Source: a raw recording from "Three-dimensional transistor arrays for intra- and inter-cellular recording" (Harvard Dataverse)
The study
The authors build arrays of three-dimensional field-effect transistors on an elastomeric substrate to record electrical signals in electrogenic cells, including cardiomyocytes.

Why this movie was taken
It is one of two calcium movies checking HL-1 cultures (mouse atrial cardiomyocyte line) before electrical recording; it is not a transistor recording. Cells carry the Ca2+ dye Fluo-4 AM in Tyrode's solution (from the paper's methods), with no stimulus or drug recorded; temperature is unknown. Both panels show the same field. Top: fluorescence, gamma 0.7, brighter when Ca2+ rises, brightest spots clipped. Bottom: dF/F against a centred 4.1 s running mean after a 3 px blur; mid-grey is no change, white +7%, black -7%. Slow changes are suppressed, and dark means below the running mean, not below rest. Frames are 0.1 s apart, covering 50.1 to 85.1 s of a very dim 92 s video (real time inferred from a "1X" label); each averages three video frames, and the camera rate is probably 10-15 Hz. About 4.7 µm per pixel. dF/F is uncalibrated; blocky texture or a faint once-a-second jump is a compression artefact. Black rectangles hide labels, an arrow and the scale bar.

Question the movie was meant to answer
Does calcium change in the unstimulated culture, and if so, where and when?

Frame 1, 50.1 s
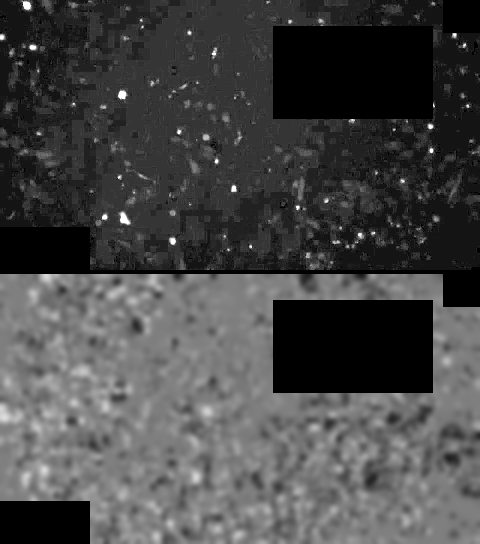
This culture is a sheet of HL-1 atrial muscle cells, about 2.3 mm by 1.3 mm of it in view, loaded with Fluo-4 so that rising cytosolic Ca2+ makes each cell brighter. In HL-1 cells generally, some cells depolarise spontaneously. The action potential opens L-type Ca2+ channels, and the entering Ca2+ releases more from the sarcoplasmic reticulum through ryanodine receptors. SERCA and the Na+/Ca2+ exchanger then clear it, while gap junctions pass the depolarisation to neighbours, so a well-coupled sheet fires as a travelling wave. With no recorded stimulus, the movie asks whether this culture generates such activity by itself, where it begins and how far it spreads.

At this moment no sheet-wide Ca2+ transient or wavefront is evident: the dF/F is a patchwork of small light and dark spots. Light spots are somewhat commoner on the left and dark ones at the lower right, which could hint at regional differences in timing, but one frame cannot separate that from noise in so dim a recording. Dark cells may be between transients or just before a rise. The brightest compact spots in the fluorescence are probably rounded, heavily loaded or Ca2+-overloaded cells, or debris; their steady brightness alone does not show firing.

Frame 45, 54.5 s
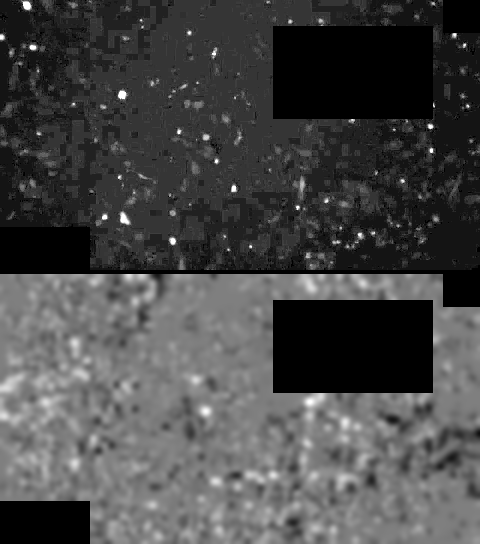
The culture is firing spontaneously, and each beat crosses the sheet from right to left. In the first, far-right cells brighten at 50.9 s, the lower middle at about 51.05 s, the central cluster and isolated upper-centre cells at 51.2 s, and the far left edge at 51.5 s. The second repeats this order at 53.25, 53.45, 53.55 and 53.85 s, about 2.4 s later. Each region goes from dark to bright within one or two frames, then falls to half its rise in about 0.6-0.9 s, as expected when an action potential triggers fast sarcoplasmic reticulum release that SERCA and the Na+/Ca2+ exchanger then clear.

The front covers roughly 2.1 mm in 0.6 s, about 3.4 mm/s. That is far too fast for Ca2+ diffusing from cell to cell and favours action potentials passed through gap junctions. The pacemaking cells probably lie at or beyond the right edge.

Now the cells are mostly between transients. Those at the far right are already dark while many on the left remain light, because the left fired last. The earlier regional hint at 50.1 s fits the same order. The smooth upper centre is probably flattened by compression rather than silent, since its few visible cells fire with both beats.

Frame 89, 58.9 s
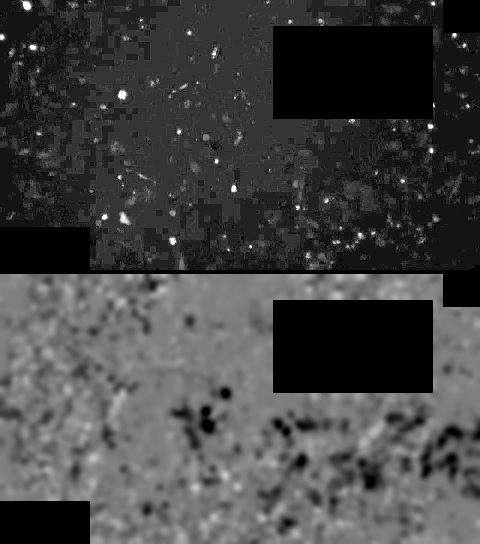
The culture has fired twice more, again from right to left across the whole field. In the first beat cells at the far right are bright at 55.2 s while the lower middle, central cluster and left are still below their running mean. The lower middle follows by 55.4 s, the cluster by 55.5 s and the far left edge by 55.8 s. The second starts at the far right at 56.9 s, reaches the cluster at 57.2 s and the far left at 57.6 s. From the far right to the cluster is about 1.2 mm, covered in 0.26-0.3 s, near 4 mm/s, which favours gap-junction conduction of action potentials over slow Ca2+ diffusion. The pacemaking cells probably still lie at or beyond the right edge.

The interval has shortened from about 2.4 s to 1.9 and then 1.8 s. Shorter cycles leave the cells less time to finish clearing Ca2+, so the second rise begins before the far left has fully recovered.

Right-side cells dim first after each beat, and now the same cells are dark: Ca2+ has been cleared, and they probably await the next beat.

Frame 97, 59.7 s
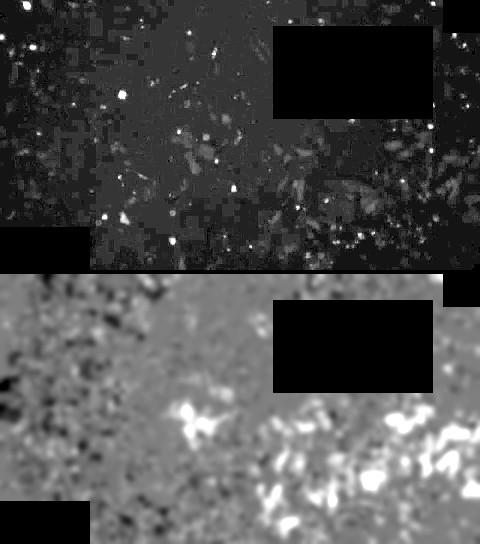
A new beat crosses the culture from right to left, resolved step by step. Cells at the right edge begin to brighten at 59.3 s and are strongly bright by 59.4 s, while the lower middle and central cluster are still dark. The lower middle fires by 59.6 s and the central cluster by 59.7 s. The front covers about 1.2 mm in roughly 0.3 s, near 4 mm/s, like the earlier beats. Each region goes from dark to bright within one or two frames, as expected when an arriving action potential triggers Ca2+ release; Ca2+ diffusion between cells would be far slower.

This beat follows the last by about 2.4 s and is the fifth in a row to enter from the right, strengthening the case for a pacemaker at or beyond that edge. The far right is still bright, so clearance lags the rise. Faint responses in the upper centre and upper right suggest these areas are not silent. The left shows no matching rise yet; the wave has not reached it.

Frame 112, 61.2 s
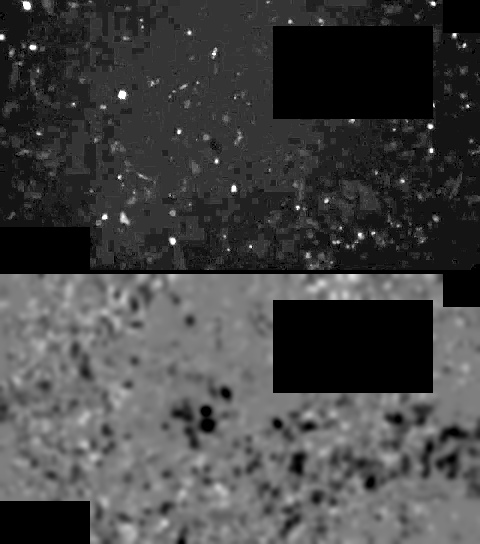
The beat that entered from the right has now crossed the whole culture. Left-side cells, mostly below their running mean until 59.9 s, are bright by 60.2 s, most strongly at the far left edge, while the right is already fading. The left fires last, about 0.6 s after the right edge. Roughly 2.1 mm in that time is about 3.4 mm/s, so gap-junction coupling probably extends across the field, though the flattened upper centre hides part of the path.

Recovery follows the same order. The far right is below its mean by 60.5 s and the central cluster by 60.7 s, while the left stays slightly bright until about 61.1 s and then becomes mixed. Each region seems to clear Ca2+ on its own clock, set by when it fired. The sharper darkening between 60.9 and 61.2 s may be partly a compression refresh. The centre, lower right and far left edge are all below their running mean, and no new front is evident about 1.9 s after this beat started.

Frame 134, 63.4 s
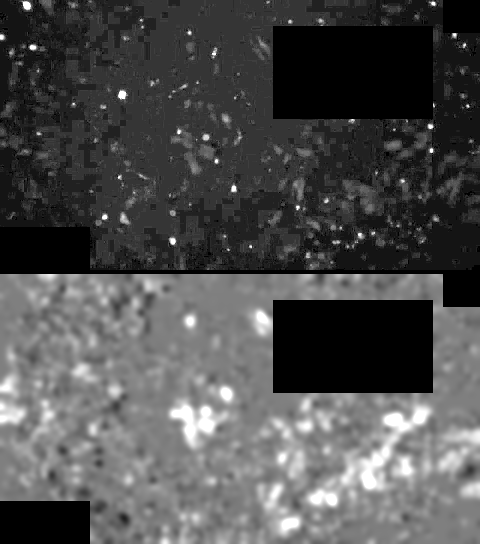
The culture fires two more beats, but activity no longer enters from the right. In the first, a few upper-left and upper-centre cells fire at 61.3 s, the central cluster at 61.5 s and the far right by 61.7 s, so the wave runs from the upper left down to the lower right. The far left edge and the cells beside it do not respond at all: their Ca2+ simply keeps falling. They had fired only about 1.3 s before, so probably they were still refractory and the wave was blocked there.

In the second beat those same far-left cells lead. They are bright by about 62.9 s with centre and right still dark; the cluster fires at 63.2 s and the far right is only now rising. About 2.1 mm in 0.6 s is near 3.4 mm/s, again fitting gap-junction conduction.

The leading site can therefore change. Probably a group of cells on the left now reaches threshold first and captures the coupled sheet. Local block followed by excitation from the blocked side is also what a re-entrant wave could produce, but its path is not seen. The cluster fires at intervals of about 1.8 and 1.7 s, so the rate hardly changes. Isolated upper-centre cells fire in both beats, so this area is not silent.

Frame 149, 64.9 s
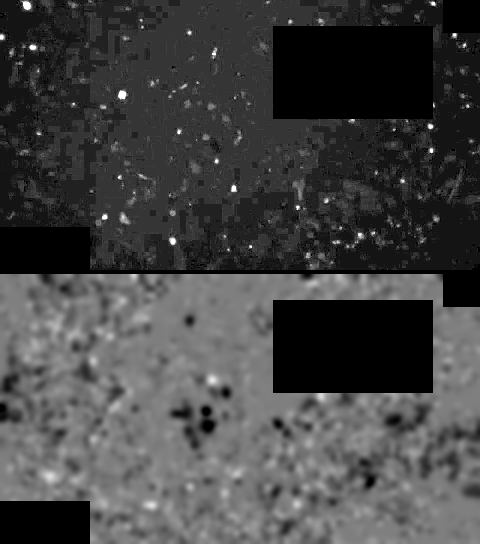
The beat that began at the far left edge finishes crossing the sheet, and the cells then clear their Ca2+. Far-right cells, only partly bright at 63.4 s with one patch still dark, are strongly bright by 63.7 s, when the central cluster is already fading.

The far left, central cluster and far right fall below their running means in that order, at about 64.0, 64.1 and 64.2 s. Most cells thus drop from bright to below the mean within about 1 s, probably through SERCA and Na+/Ca2+ exchange. The far right fired about 0.2 s after the centre but recovers only about 0.1 s later, so it seems to clear Ca2+ somewhat faster. One upper-centre cell behaves differently: its transient is two to three times its own usual size and stays above the mean until about 64.5 s, outlasting the others. An unusually large sarcoplasmic reticulum release would explain this as well as weak Ca2+ removal.

The culture is now between beats. No new front has appeared about 1.5 s after the centre was bright, still within the recent 1.7-1.8 s intervals, so this is not yet a pause.

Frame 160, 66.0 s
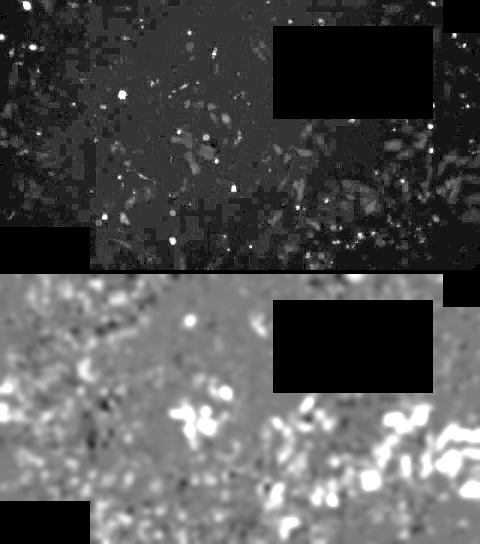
The culture fires a second consecutive beat from the far left edge, and a third in a row led from the left half, so that side appears to have become a stable leading site, at least for now. Until 65.3 s the sheet rests, and right-side cells darken further as they finish clearing Ca2+. Cells at the far left edge are bright by 65.5 s, the central cluster and two upper-centre cells by 65.8 s, and far-right cells, still dark then, by now. Crossing about 2.1 mm in roughly 0.5 s gives about 4 mm/s, similar to earlier beats and consistent with gap-junction conduction.

The central cluster last fired about 2.5 s ago, so the interval has lengthened and the 1.7-1.8 s rhythm noted earlier did not hold. Probably the left-side pacemaking cells depolarised more slowly to threshold this time. The visible sheet's quiet period before a fresh left-edge start fits a focal pacemaker better than re-entry, though a circuit outside the field remains possible.

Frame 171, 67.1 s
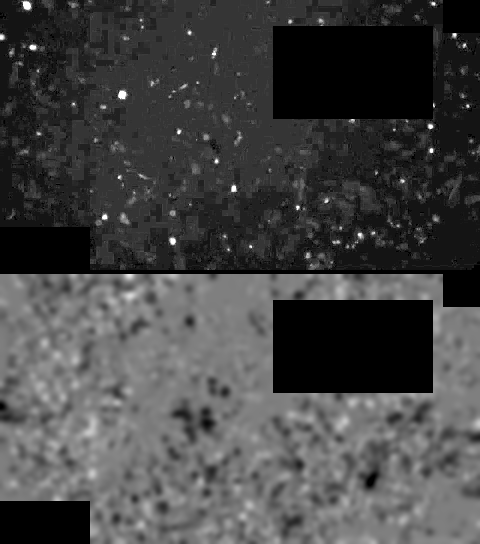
The cells are now relaxing: they remove the Ca2+ released by the third consecutive left-led beat, in roughly the order they fired. The far left has largely faded by 66.5 s. The central cluster shrinks to a few light cells by 66.6 s and is below its running mean by 66.9 s, while far-right cells keep traces of brightness to 66.8 s and are dark now. Although the far right fired about 0.3 s after the cluster, it crosses its mean only about 0.1 s later, so Ca2+ removal seems quicker there. Each region fades in place over about 1 s, against a rise of one or two frames, as expected when fast ryanodine-receptor release is followed by slower pumping, probably by SERCA and Na+/Ca2+ exchange. The sharper final darkening may be partly a compression refresh.

The two upper-centre cells fade by 66.3-66.6 s, before the central cluster, so the suggestion of weaker Ca2+ removal there gains no support. Two faint cells in the upper right lighten between 66.2 and 66.7 s, possibly late responders. No new front has appeared; at about 1.3 s after the centre fired, the next beat is not overdue.

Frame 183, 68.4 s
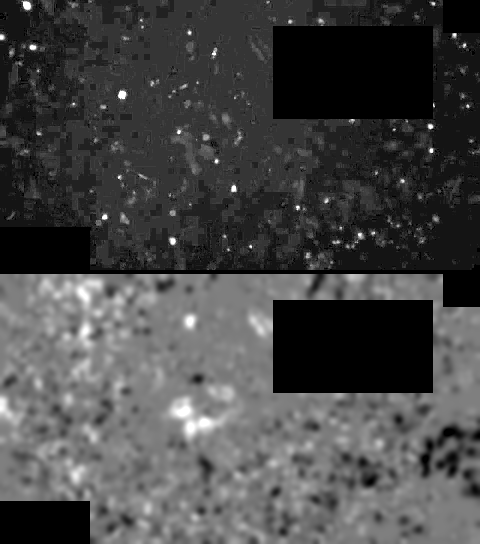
The culture starts another beat led from the left half, after resting until about 68.0 s. This time the first cells are in the upper left and upper centre, light by 68.2 s while the far left edge and central cluster are still below their running mean. By now the far left edge, the cluster and both upper-centre cells are bright, and the cluster also brightens in the raw fluorescence. Far-right cells are still dark, so the wave has not visibly reached them. The far left edge and the cluster fire almost together, so the front is spreading down from the upper left rather than across from the left edge.

The leading group has therefore shifted from the far left edge, used at 62.8 and 65.4 s, to the upper left, as in the beat at 61.3 s; the true origin may lie beyond the field. A dark spot just above the cluster is not evidence of a silent cell, because its raw fluorescence is already rising.

The cluster fired about 2.6 s after its last beat, so the slower rhythm persists, probably reflecting slower pacemaker depolarisation. Its steady darkness until 68.2 s followed by an abrupt rise fits triggered sarcoplasmic reticulum release rather than gradual Ca2+ loading.

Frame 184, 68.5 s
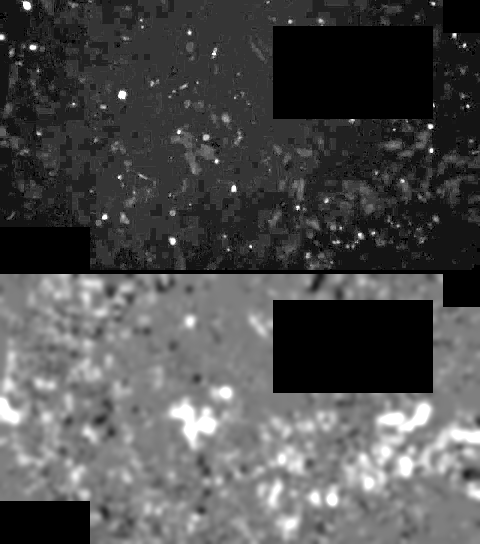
The beat that began in the upper left has now reached the right half of the sheet, where cells from the lower middle to the far right release Ca2+ almost together. Far-right cells go from well below their running mean to strongly bright in one 0.1 s step, and their outlines also appear in the raw fluorescence. One patch at the far right edge is still dark, so a few cells probably fire slightly late.

From the first upper-left cells, the far right lies about 2 mm away and fires roughly 0.3 s later, an apparent 7 mm/s. The front sweeps down as well as rightward, so much of the right half is reached nearly at once and this apparent speed overstates conduction; the order of arrival across the whole sheet fits about 4 mm/s, as in earlier beats. The lower middle and far right, about 0.7 mm apart, cannot be ordered in these frames. Such a spread still favours gap-junction conduction.

The central cluster and far left keep brightening, so their Ca2+ is still rising, before net clearance.

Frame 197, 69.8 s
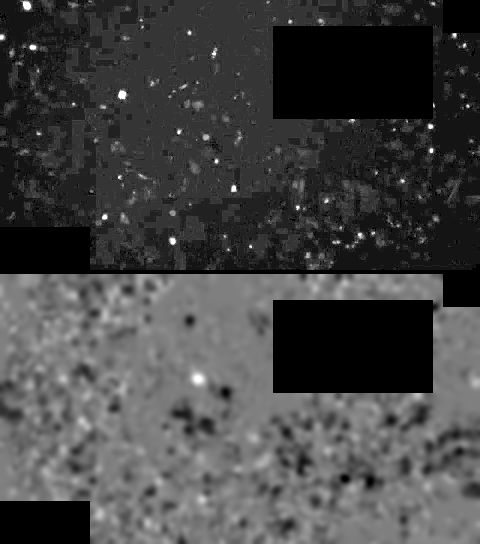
The sheet has completed the beat that came from the upper left, and the cells are pumping Ca2+ back down. The dark patch at the far right edge is no longer below its mean by 68.7 s and its neighbours are bright, so those cells probably fired up to 0.2 s late rather than failing to respond. This time recovery is nearly simultaneous: the far left, central cluster and far right all cross their running means between about 69.1 and 69.2 s, although the right fired about 0.1 s last. Right-side cells therefore seem to clear Ca2+ a little faster. The abrupt loss of brightness across the field by 69.2 s may be partly a compression refresh.

One cell just above the cluster breaks step. Its raw fluorescence begins to rise with the beat, but instead of falling it climbs until about 69.4 s and stays bright now. It keeps the same position as it brightens, so this is more likely a slow, prolonged Ca2+ rise in that cell than drifting debris, perhaps independent or poorly cleared release. No new front has appeared about 1.4 s after the cluster fired.

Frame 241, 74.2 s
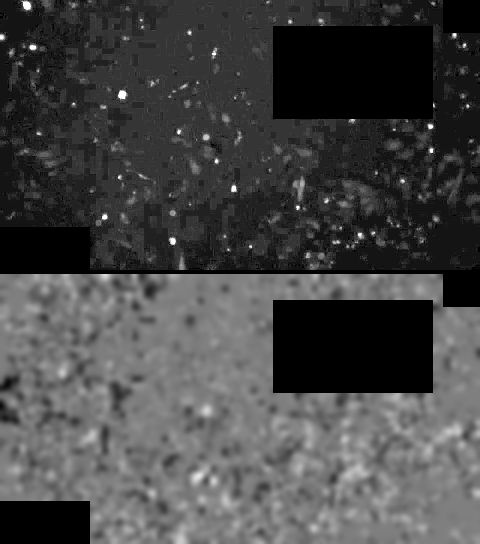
The culture keeps beating on its own and speeds up: the central cluster fires at about 70.1, 71.8 and 73.4 s, at intervals of 1.75, 1.75 and 1.6 s, with Ca2+ largely cleared between. The earlier slowing did not last; perhaps the leading cells now depolarise to threshold sooner.

All three beats start in the upper left and upper centre, about 0.15 s before the cluster, and end at the far right 0.15-0.2 s after it. The lead has thus stayed in the upper left since 68.1 s. In the first two, the far left edge fires with the cluster or up to 0.1 s after it. In the third, only the inner part of the upper left fires: the far left edge and the cells beside it show no rise, as in the beat at 61.3 s. They had fired about 1.3 s before the wave began, so they were probably still refractory, which would make a short interval from the upper-left site enough to block conduction into that region.

The out-of-step cell above the cluster stays bright through 70.5 s and fades by about 71.7 s without moving, so a slow Ca2+ rise lasting some 3 s in one cell is likelier than drifting debris.

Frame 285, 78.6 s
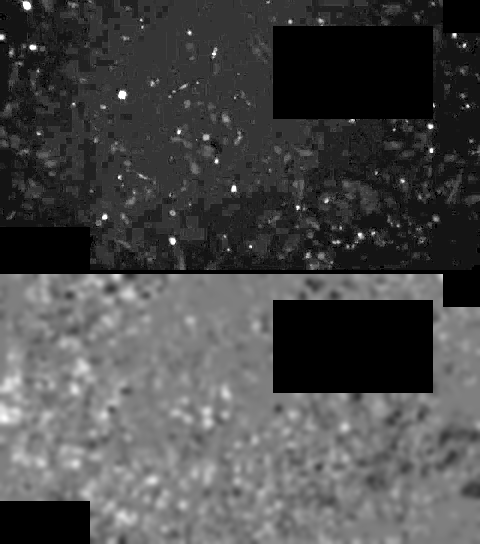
The culture fires two more beats, and the leading side switches back from left to right. In the first, the far left edge fires at 74.8 s, while the central cluster and right-side cells are below their running mean; the cluster follows at 75.25 s and the far right at 75.5 s. The far left thus leads directly after the beat it failed to join, as it did at 62.8 s.

In the second, the far right fires at 77.55 s, the cluster at 77.8 s and the far left edge at 78.05 s, covering about 2.1 mm in 0.5 s, near 4 mm/s. Now the left is still bright, the cluster is fading and the far right is below its mean, because the left fired last.

Probably a right-side pacemaking group reached threshold first this time, showing that neither side holds the lead permanently; re-entry outside the field cannot be excluded. The cluster's intervals are about 1.85 and then 2.6 s. The longer wait before the right took over suggests that the left-side lead had slowed or paused, leaving time for slower pacemaking cells on the right.

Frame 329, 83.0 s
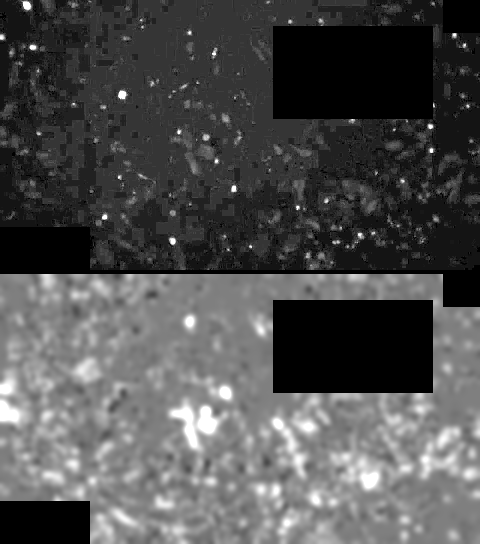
The culture fires two more beats, both led from the right. At 79.3 s the first starts: the far right and lower middle fire within about 0.1 s of each other, the central cluster at 79.5 s and the far left edge at 79.8 s. The left-side brightness at 78.6 s was therefore the tail of the previous right-led beat. In the second, the far right fires at 82.3 s while the cluster and far left are still dark, the cluster at 82.55 s and the far left at 82.7 s, and now the whole sheet is bright. A right-side group holds the lead again, though re-entry from outside the field remains possible.

One upper-centre cell gives an oversized, prolonged transient in the first beat, strongly bright around 80 s, as it did at 63.4 s but not in the beats between. This points to occasional large Ca2+ release in that cell.

The cluster's interval is 1.7 s and then 3.0 s, so the rhythm has slowed. Its bright response now does not mean a larger Ca2+ release: its raw rise is about the same as in earlier beats, and the long pause lowers the running mean.

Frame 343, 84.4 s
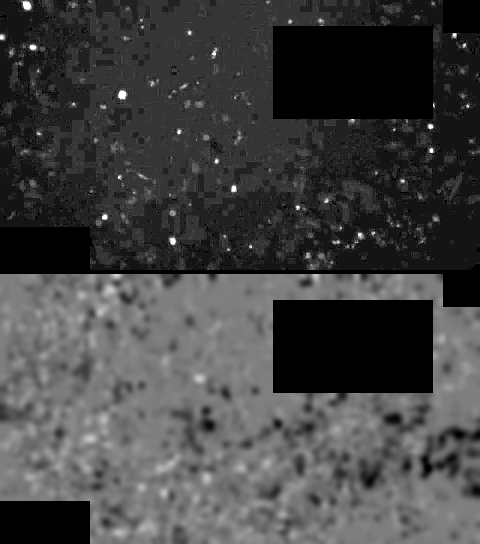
The sheet is relaxing from its right-led beat, and the cells lower their Ca2+ in right-to-left order. Far-right cells have largely faded by 83.2 s and are below their running mean by 83.5 s, when the central cluster and far left edge still hold bright cells. The cluster shrinks to a faint trace by 83.7 s and is clearly dark by 84.2 s. The left fades to a mixed pattern, with only its edge slightly dark now. This order agrees with the right having fired first.

The roughly 0.7 s lag in darkening between right and centre exceeds the 0.24 s by which the right fired first. The far right's raw fluorescence falls to half its rise in about 0.67 s, against about 0.9 s in the cluster and far left, and it recovered faster than both in nearly every earlier beat whichever side led. Cells on the right probably clear Ca2+ faster, through SERCA or Na+/Ca2+ exchange, or have shorter action potentials. The upper-centre cells fade before the cluster, again giving no sign of weak Ca2+ removal there.

No new front has appeared about 1.4 s after the cluster was at its peak, within the intervals already seen, so this is rest rather than failure.

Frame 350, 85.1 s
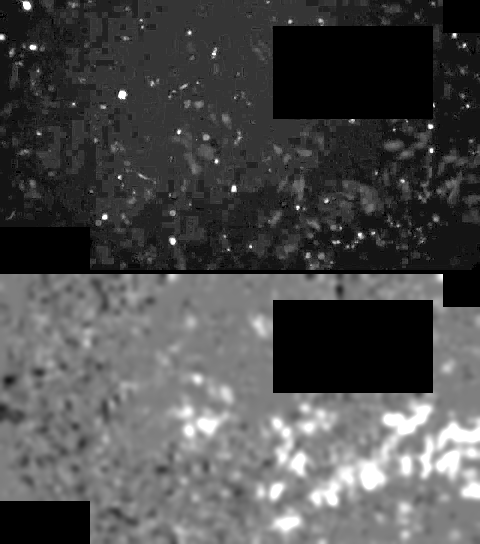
The culture fires another right-led beat, and its Ca2+ front is clearly resolved. After resting dark until 84.6 s, cells at the far right edge brighten at 84.8 s, the rest of the right side at 84.9 s, the lower middle at 85.0 s, and the central cluster and an upper-centre cell now. The left is not yet visibly firing. Each region switches from dark to bright within about 0.1 s, as expected when an arriving action potential triggers sarcoplasmic reticulum release.

The front covers about 1.3 mm in roughly 0.3 s, near 4-5 mm/s, again favouring gap-junction conduction and similar to the first right-led beats.

The right edge last began firing about 2.5 s ago, so a right-side pacemaker probably retains the lead for a fourth beat, though one beyond the field or re-entry remains possible. Unstimulated Ca2+ activity here is thus mostly propagated beats with a shifting leading side and a variable interval.

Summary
HL-1 cells fire action potentials without stimulation. In HL-1 cells generally, these open L-type channels and trigger ryanodine-receptor release, SERCA and Na+/Ca2+ exchange clear the Ca2+, and gap junctions pass the excitation on. Here the sheet fires 17 propagated beats in 35 s: regions brighten within 0.1-0.2 s and mostly clear in about 1 s.

The first five beats entered from the right (50.9-59.3 s). The lead then moved to the left half. Beats began in the upper left at 61.3 s and at 68.1, 69.9, 71.65 and 73.2 s, and at the far left edge at 62.8, 65.4 and 74.8 s. The last four beats again came from the right (77.55, 79.3, 82.3 and 84.8 s). Twice, at 61.3 and 73.2 s, the far left region did not respond to a beat from the upper left, and it led the next one. Fronts moved at roughly 3-5 mm/s, favouring electrical conduction through gap junctions over Ca2+ diffusion. Intervals at the central cluster ran from 1.6 to 3.0 s, averaging about 2.1 s.

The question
Yes: calcium changes in the unstimulated culture, repeatedly and across most of the field. The movie answers "whether" and "when" clearly, and "where" in part. Every beat has a readable order. The best evidence is the ordered spread at 50.9-51.5 and 59.3-60.0 s (right to left), 65.4-66.0 s (left to right), 68.1-68.4 s (from the upper left) and 84.8-85.1 s (right to left), with rest frames such as 61.2 and 67.1 s between. The central cluster, lower right and far left edge respond most strongly; the rest of the left is weaker. The upper centre is largely flattened by compression, though its few visible cells fire with the beats. The true origins, which may lie outside the field, calibrated Ca2+ amplitudes and any slow Ca2+ drift are not shown, and voltage was not measured.

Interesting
First, the lead passed from the right to the left half and back, and a short interval twice blocked conduction into the far left, about 1.3 s after that region last fired. Competing pacemaker groups could win by small differences in depolarisation rate, and refractoriness could explain the block. A re-entrant circuit outside the field is possible, but the rate here, about 0.5 Hz, is well below the mean of 2.7 Hz reported for re-entry in an HL-1 subclone (PMC6004038). I am confident of the reversals and the failed responses, but not of the cause. Wider-field voltage mapping, then If or Na+/Ca2+ exchange inhibition, or local ablation of a leading site, would test this.

Second, conduction is slow even for HL-1 cells: 20 mm/s is cited for the original line, 4-41 mm/s was measured in its clones, and those clones were about ten times slower than mouse atrial myocytes (PMC3938655). In that work gap-junction block slowed conduction far more than Na+ channel block, so sparse coupling is a likely cause here, though temperature is unknown. Connexin staining and faster imaging with a gap-junction blocker and a Na+ channel blocker would test this.

Third, the far right consistently recovers faster: its raw fluorescence falls to half in about 0.64 s, against 0.85-0.88 s in the centre and far left, whichever side leads. Faster Ca2+ removal or shorter action potentials could explain this; the difference is moderately certain because the fluorescence is uncalibrated. Ratiometric imaging during fixed-rate pacing, with caffeine pulses and SERCA inhibition, would test it.

